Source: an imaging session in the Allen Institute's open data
# What visual cortex does between pictures, in a mouse that ran instead of working

This mouse was meant to lick for water whenever a flashed picture changed. She answered 2 of 342 changes and spent the session running, about 2.4 km in 75 minutes. Her failure left an unusually plain view of primary visual cortex: nearly 3,900 neurons at eight depths, seeing the same eight pictures for an hour, with almost no licking or reward mixed in.

The tissue behaved as three tiers. A thin middle band answered first and marked both the arrival and the removal of a picture. The cells above it responded sparsely and faded with repetition. The cells below it were busy, and did their most surprising work while the screen was blank. They paused together just after each picture vanished. Then about one in six fired in the grey gap, usually after particular pictures only, and their signal doubled as the picture repeated. A picture could also do the opposite, holding cells down through flash and gap alike.

## The circuit and the experiment

In the textbook account, signals from the thalamus arrive mainly in layer 4 of primary visual cortex. They pass up to the sparsely firing layers 2 and 3, and down to layer 5, whose large cells carry much of the output. Inhibitory neurons shape each step.

The mouse, a five-month-old female, made the calcium indicator jGCaMP8s in excitatory and inhibitory neurons alike, tethered to ribosomes to concentrate it in cell bodies. The two classes cannot be told apart here, but most cells will be excitatory. A two-photon microscope followed 3,879 cells in a column 400 µm wide, about 9.5 times a second. I call the planes at 49–129 µm the upper tier, those at 168 and 208 µm the middle tier, and those at 246–324 µm the lower tier. Activity is given as percentage change in fluorescence, and differences in percentage points.

The session belongs to an early stage of training. A natural picture appeared for 250 ms, followed by 500 ms of grey, and typically repeated twelve times before another replaced it. Five minutes of plain grey came before and after the task, and ten showings of a 30-second film closed the session. All measurements below come from this one session; other work is named as such.

## A thin band answers first

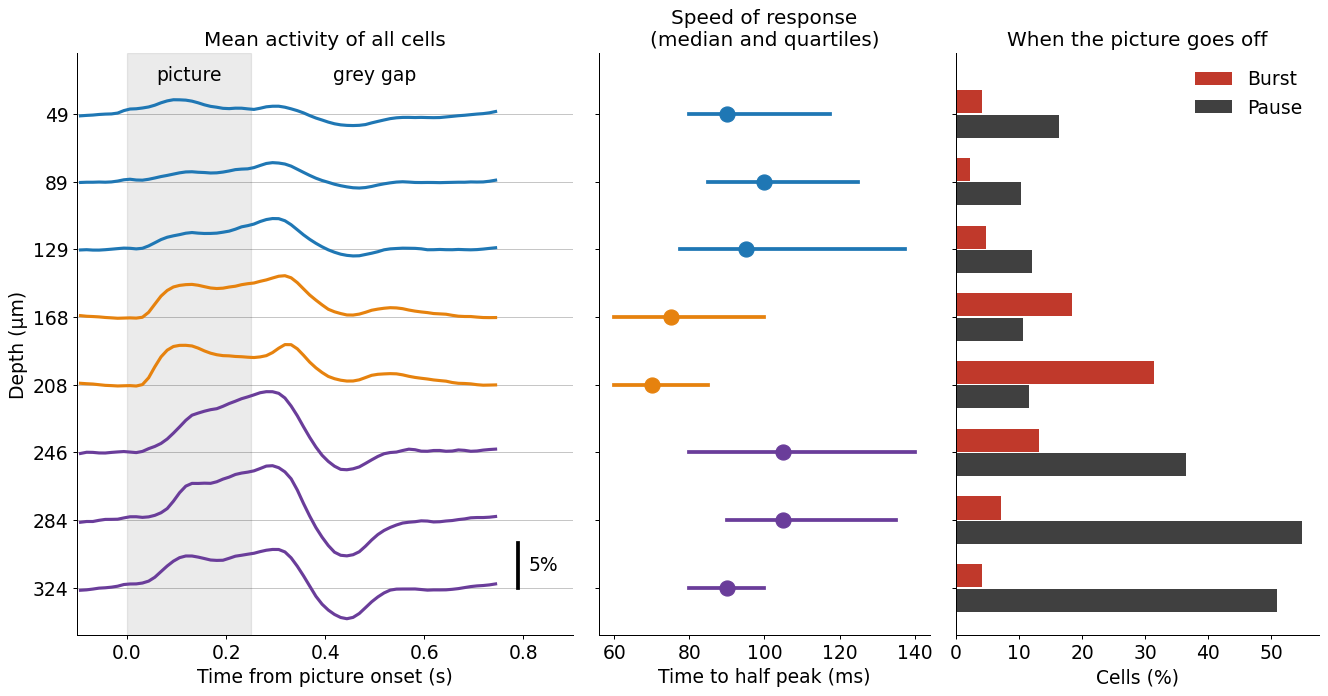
Strongly responding cells at 208 µm reached half their peak a median of 70 ms after a picture appeared, and those at 168 µm took 75 ms. Upper cells took 90–100 ms. Cells at 246 µm, only 38 µm beneath the fastest plane, took 105 ms, and the deepest cells 90 ms. Timing this fine is possible because thousands of flashes fell at different moments between microscope frames. The 35 ms step remained among cells with responses of equal size, and the clocks of the eight planes agreed to about 2 ms.

The fast band also signalled the end of a picture. A quarter of middle cells, and 31% at 208 µm, gave a burst that peaked about 85 ms after the screen returned to grey. Only 4% of upper and 9% of lower cells did so.

Early responses to both edges of a flash are what direct thalamic input should produce, so the band is probably layer 4 or its upper border. Beneath it, the typical cell's activity on plain grey was at least twice as high at 246–284 µm as in any plane above. Cell outlines also widened, from 10.3 µm at 208 µm to 12.7 µm in the deepest plane. Both suggest a passage into layer 5, which has the highest firing rates in electrode recordings (Senzai and colleagues, 2019). The two signs do not line up, however: cells at 246 µm were still small, and the large deepest cells were much quieter. These depths are also much shallower than the usual ones for those layers. The window may have compressed the cortex, or the depth scale may be offset. The tiers are measured; their layer names are a guess.

## Lower cells pause when the picture goes off

Just after the middle band's closing burst, the lower tier fell quiet. At 284 and 324 µm, mean activity dropped from about 5% before the flash to 1.4%, reaching bottom 195 ms after the picture disappeared. For about 140 ms it lay below the level these cells kept on plain grey. A reliable dip of at least two points appeared in 46% of lower cells, against 11–12% in the other tiers. The picture's removal set the timing: when a flash happened to last 33 ms longer, burst and pause came about that much later.

The pause was not fatigue after firing. Cells dipped by 3.8 points even after pictures that had not driven them. It followed all eight pictures, and was about as deep when the mouse stood still as when she ran (2.9 and 3.2 points).

A wave of inhibition recruited by the closing burst would fit the order of events, as would a brief loss of thalamic drive. Two observations caution against a special pathway from the middle tier to the lower one. Pictures that gave bigger bursts gave only slightly deeper pauses, an unconvincing trend across eight pictures. And upper cells dipped at the same moment, by a similar proportion of their much lower estimated firing. The pause may reach much of the column and show best where there is most activity to lose.

## Some suppressed cells fire in the gaps, others stay down

In 12% of cells, at least one picture pushed activity five points or more below its level just before the flash. These cells averaged 8% on plain grey, 10% during the suppressing picture, and 21% in the gaps between its flashes. Much of the drop therefore interrupted activity that the picture's own earlier flashes had set off. But the picture did more than cancel that activity. Calcium from the gap lingers into the flash, and once its decay is allowed for, estimated firing fell below its plain-grey level in about three quarters of cases.

In all, 446 cells were clearly more active late in the gap than either during the picture or on plain grey. These gap cells included three quarters of the cells just described, partly by definition. They made up 5% of the upper tier, 12% of the middle and 17% of the lower. They were choosy, although the screen was the same grey every time: 65% qualified for just one of the eight pictures. They were not a wholly separate class, since 62% were also excited in the ordinary way by some picture.

A second kind of suppression was just as common, but shows only against plain grey. In 13% of cells, and 23% of the lower tier, a picture held activity at least five points below its plain-grey level. Typically just one picture did so. These cells sank from 9% on plain grey to about −1% within three flashes, and stayed there through the gaps. Only a third were gap cells for any picture. Lasting inhibition, or the withdrawal of steady excitation, could keep them down.

While the screen was blank, the cortex therefore held a record of what had just been shown. Activity in the last 100 ms of a gap identified the preceding picture 99.7% of the time, in trials withheld from the readout. Lingering calcium from the flash contributes to that figure. It cannot explain the gap cells, whose signal rose after the picture had gone.

Other work has found a late depolarisation in mouse visual cortex beginning about 0.4 s after a flash (Minamisawa and colleagues, 2017). VIP interneurons, which inhibit other inhibitory cells, ramp up between familiar pictures in this task (Garrett and colleagues, 2020). Some gap cells may be VIP cells, but their number, depth and selectivity suggest that many are excitatory. The likeliest cause is a rebound from picture-specific inhibition, or a negative afterimage inherited from the retina. The fixed rhythm leaves anticipation possible, but similar ramps appear in naive mice given unpredictable timing (Huang and colleagues, 2026).

## Repetition drains some cells and fills others

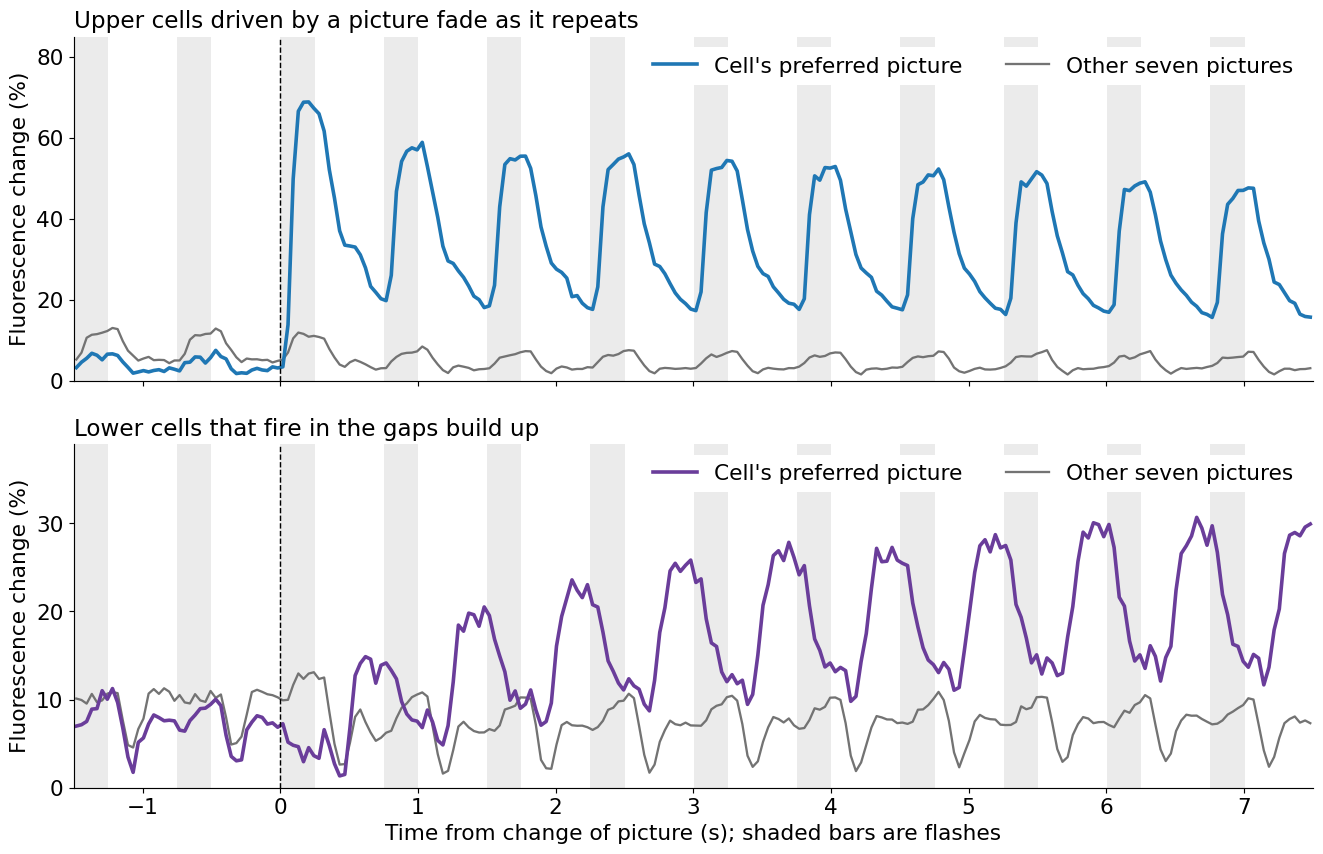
Upper cells driven strongly by a picture faded steadily, from 61% on its first flash to 43% on its tenth, a loss of 29%. Middle and lower cells lost 18%, most of it by the second flash. Later flashes ride on leftover calcium, so firing probably fell further.

Lower gap cells went the other way. After their preferred picture, activity climbed from 14% in the first gap to 29% in the tenth, with a time constant of about 2 s. After the other pictures it stayed at 6–8%. These figures come from trials that played no part in choosing the cells. Upper and middle gap cells also grew, by roughly half or more. The lower tier's climb appeared in 88% of 346 picture sequences, and persisted when running speed was steady.

A broader recovery ran alongside it. Across all cells at 246–284 µm, mean gap activity rose from 4.2% to 6.3%, but about two thirds of that rise came from cells that were not gap cells. Each change of picture knocked their gap activity below its plain-grey level, and it took about 3 s to return.

The gap cells' climb lifted the whole flash cycle, which raises the worry that calcium was simply piling up. About a hundred lower cells offered a test, because they fired in the gaps of one picture and during the flashes of another. Averaged over the cycle, their activity tripled for the first picture, from 7% to 21%, yet stayed near 18% for the second. The estimated firing of lower gap cells also rose, though by about 60% rather than double. Not all gap firing grew, however. Cells that fired strongly in the very first gap held level at about 24%.

Opposing forms of adaptation are known in layers 2 and 3, where parvalbumin interneurons promote fading and a subset of somatostatin interneurons promotes growth (Heintz and colleagues, 2022). Here the gap cells' growth was specific to a picture and strongest in the lower tier. My guess is that inhibition recruited by a picture weakens over a few seconds and gradually releases these cells. A strengthening afterimage would do much the same. Either way, lower cells carry a rough measure of how long the scene has stayed unchanged.

## The cortex registered the changes that the mouse ignored

A changed picture evoked 2.7 times the mean response of the preceding repeat in the upper tier, and 1.6 times in the other two. Response here means the rise from just before the flash, and by that measure strongly driven upper cells themselves gave about twice as much to a first flash as to a tenth. But they were not the only source. In the upper tier, more than half of the extra fluorescence came from cells that did not count as excited by that picture's repeats. A new picture briefly recruited a broad fringe of weak responders, which then dropped out.

On withheld trials, the population distinguished a change from the preceding repeat with 94% accuracy, where chance is 50%. Accuracy was 95% in the first half of the hour and 93% in the second. The identity of the picture could be read correctly on more than 99.9% of flashes.

The mouse showed little sign of using any of this. She slowed by 1–2 cm/s after changes, a marginal effect. She licked for the five free rewards at the start, so she could reach the spout. After the first two minutes she licked only around four halts. Her failure was not for want of a signal in this part of cortex. Adaptation probably supplies that signal automatically, because a new picture arrives through inputs that have been resting. Whether she lacked the rule or the motivation cannot be told.

## Responses shrank early in the hour, then held

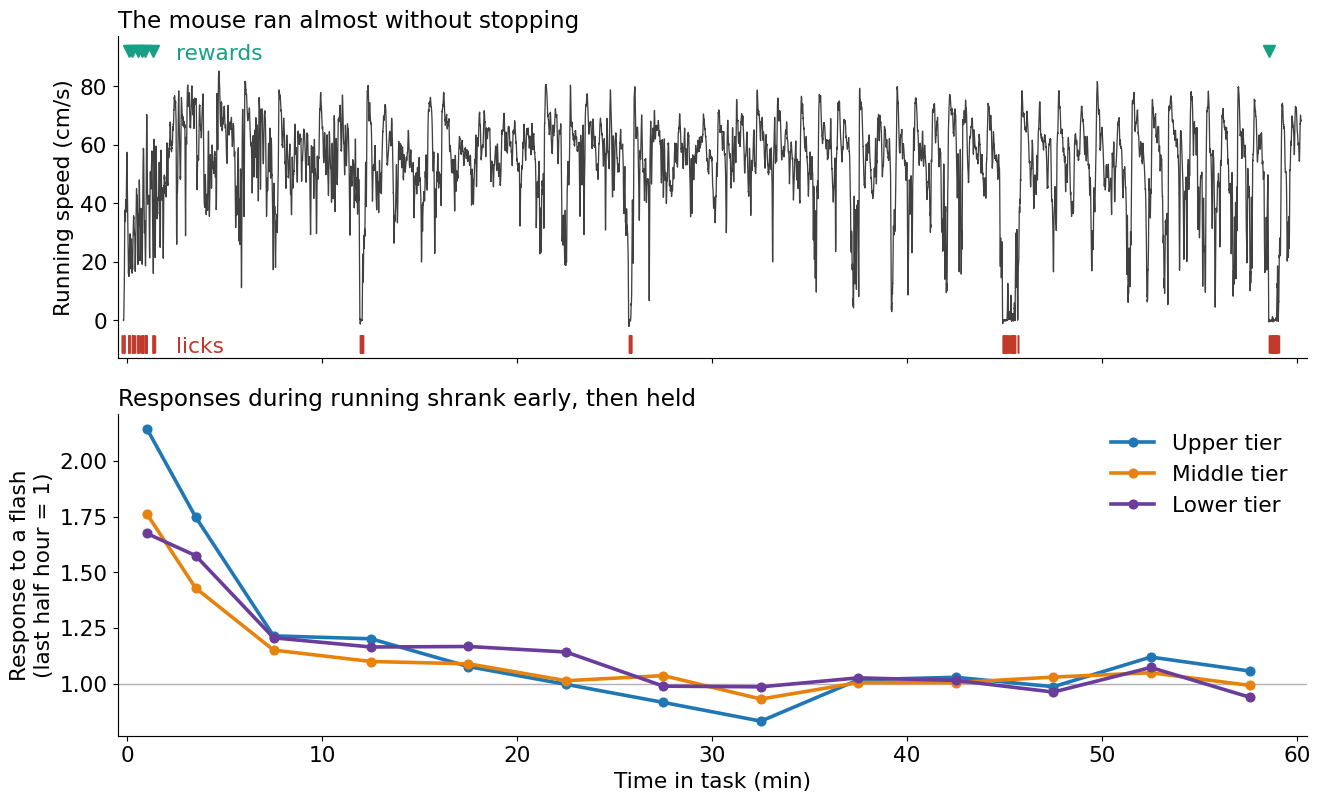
The mouse ran at a median of 56 cm/s and was moving during 96% of flashes. Against that background, responses in the first two minutes were 1.7 to 2.1 times their eventual size, or 1.4 to 1.7 times for flashes away from licking. Most of the excess was gone within ten minutes, and the rest by about half an hour. At matched running speeds, responses in the last half hour were smaller than in the first ten minutes by 34% in the upper tier, 22% in the middle and 25% in the lower.

The tiers lost response in different ways. In the upper and middle tiers, the strongest responses lost most, as if gain had been turned down. Between the first and last quarter hours, excited upper cells' response to their best picture fell from 20.4 to 17.0 points, while that to their worst moved by less than one point. In the lower tier, activity during the flash barely changed, while activity in the gaps rose by about a quarter. There the response shrank mainly because the floor came up. That rise outlasted the pictures: lower cells averaged 4% on plain grey before the task and 6% after it.

Bleaching and drift are poor explanations. Raw brightness fell by at most about 5% in any plane, and only after the first ten minutes, and the focal planes moved less than 3 µm. Growing inhibition with familiarity would fit the upper two tiers. A change in arousal could affect all three, since the opening minutes held nearly all the rewards and steady running does not guarantee steady alertness. State seemed to matter. During the rare halts, responses fell to about two thirds of their running size in the upper and middle tiers, and to one third in the lower. That comparison rests on only 160 flashes, many accompanied by licking.

## Cells with no clear response live near the surface

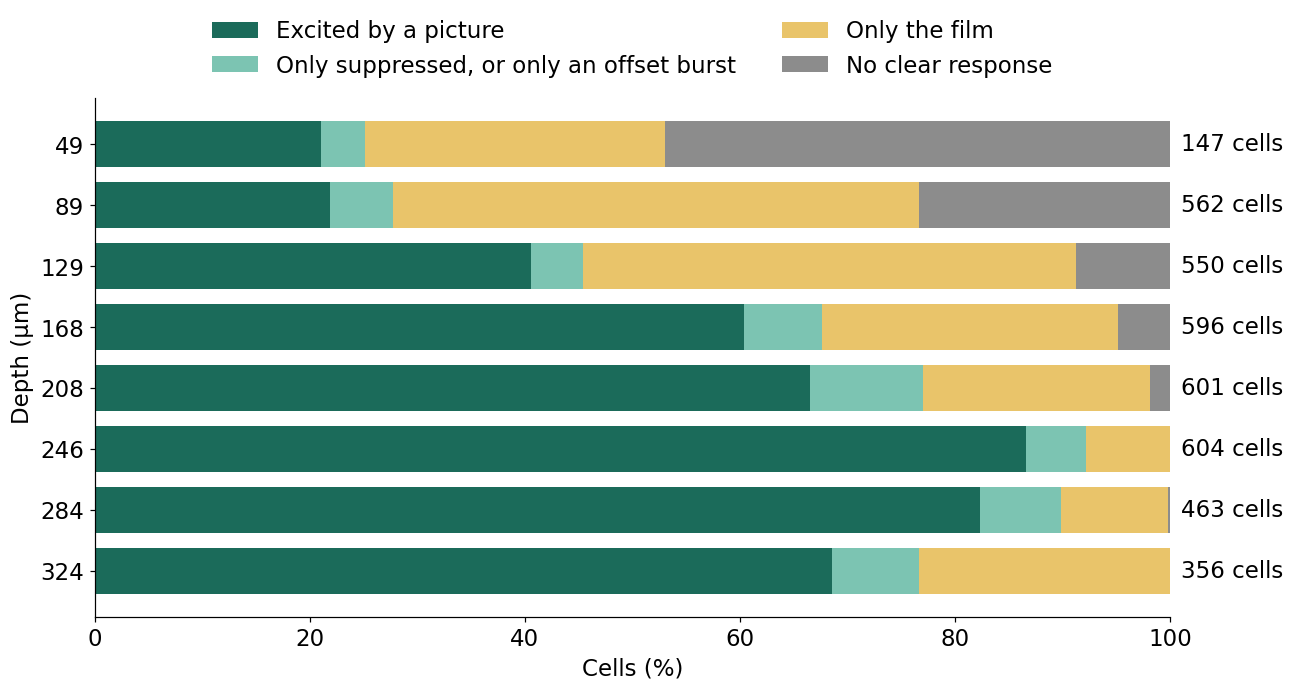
Overall, 59% of cells were reliably excited, by at least five points, by one or more pictures, typically two of the eight. The share rose from 21% in the top plane to 87% at 246 µm, then eased to 69% in the deepest. Shuffled flash times produced almost no such cells. Responsiveness to gratings also nearly doubles from layer 2 to layer 4 (O'Herron and colleagues, 2020); the gradient here was steeper.

Of 1,324 cells with no clear flash response, 78% followed the film repeatably, though often weakly. Eight pictures are evidently too few to find what many cells prefer. That left 289 cells, or 7.5%, with no clear response to either. They made up 20% of the upper tier and 3% of the middle, but just one of the 1,423 lower cells. The total depends on the standard of proof, ranging from 1% if any faint modulation counts to 16% if film responses must be robust.

Most of these cells were plainly alive: 77% produced at least ten large calcium transients. They were about half as bright as their neighbours, so some weak responses will have been missed. Yet among cells of similar brightness the gradient survived, at 14%, 4% and zero from top to bottom. Superficial cells probably sit further from firing threshold and need a closer match to their preferred input. Some in the top plane may be layer 1 interneurons that listen mainly to non-visual signals.

## How far the picture holds

A little screen light reached the detector, mimicking a suppression of about one point during each flash. It was removed from the picture responses, and its sharp edges confirmed the timing. Its sign suggests that all eight pictures were darker than the grey, so the burst and pause may partly answer a brightening of the screen. The depth gradient, offset burst, pause, build-up and slow decline all survived a harsher subtraction of the glow surrounding each cell, although the pausing fraction in the two deepest planes fell from just over half to about 40%. Almost no cells appeared in two planes.

This remains one column in one mouse, with no measure of pupil size or eye position, and calcium is an indirect report of firing. Its clearest lesson is that the grey between pictures is not a resting baseline. In the lower tier especially, that half second contains a shared pause, picture-specific firing and suppression, and a slowly growing trace of the last several seconds.

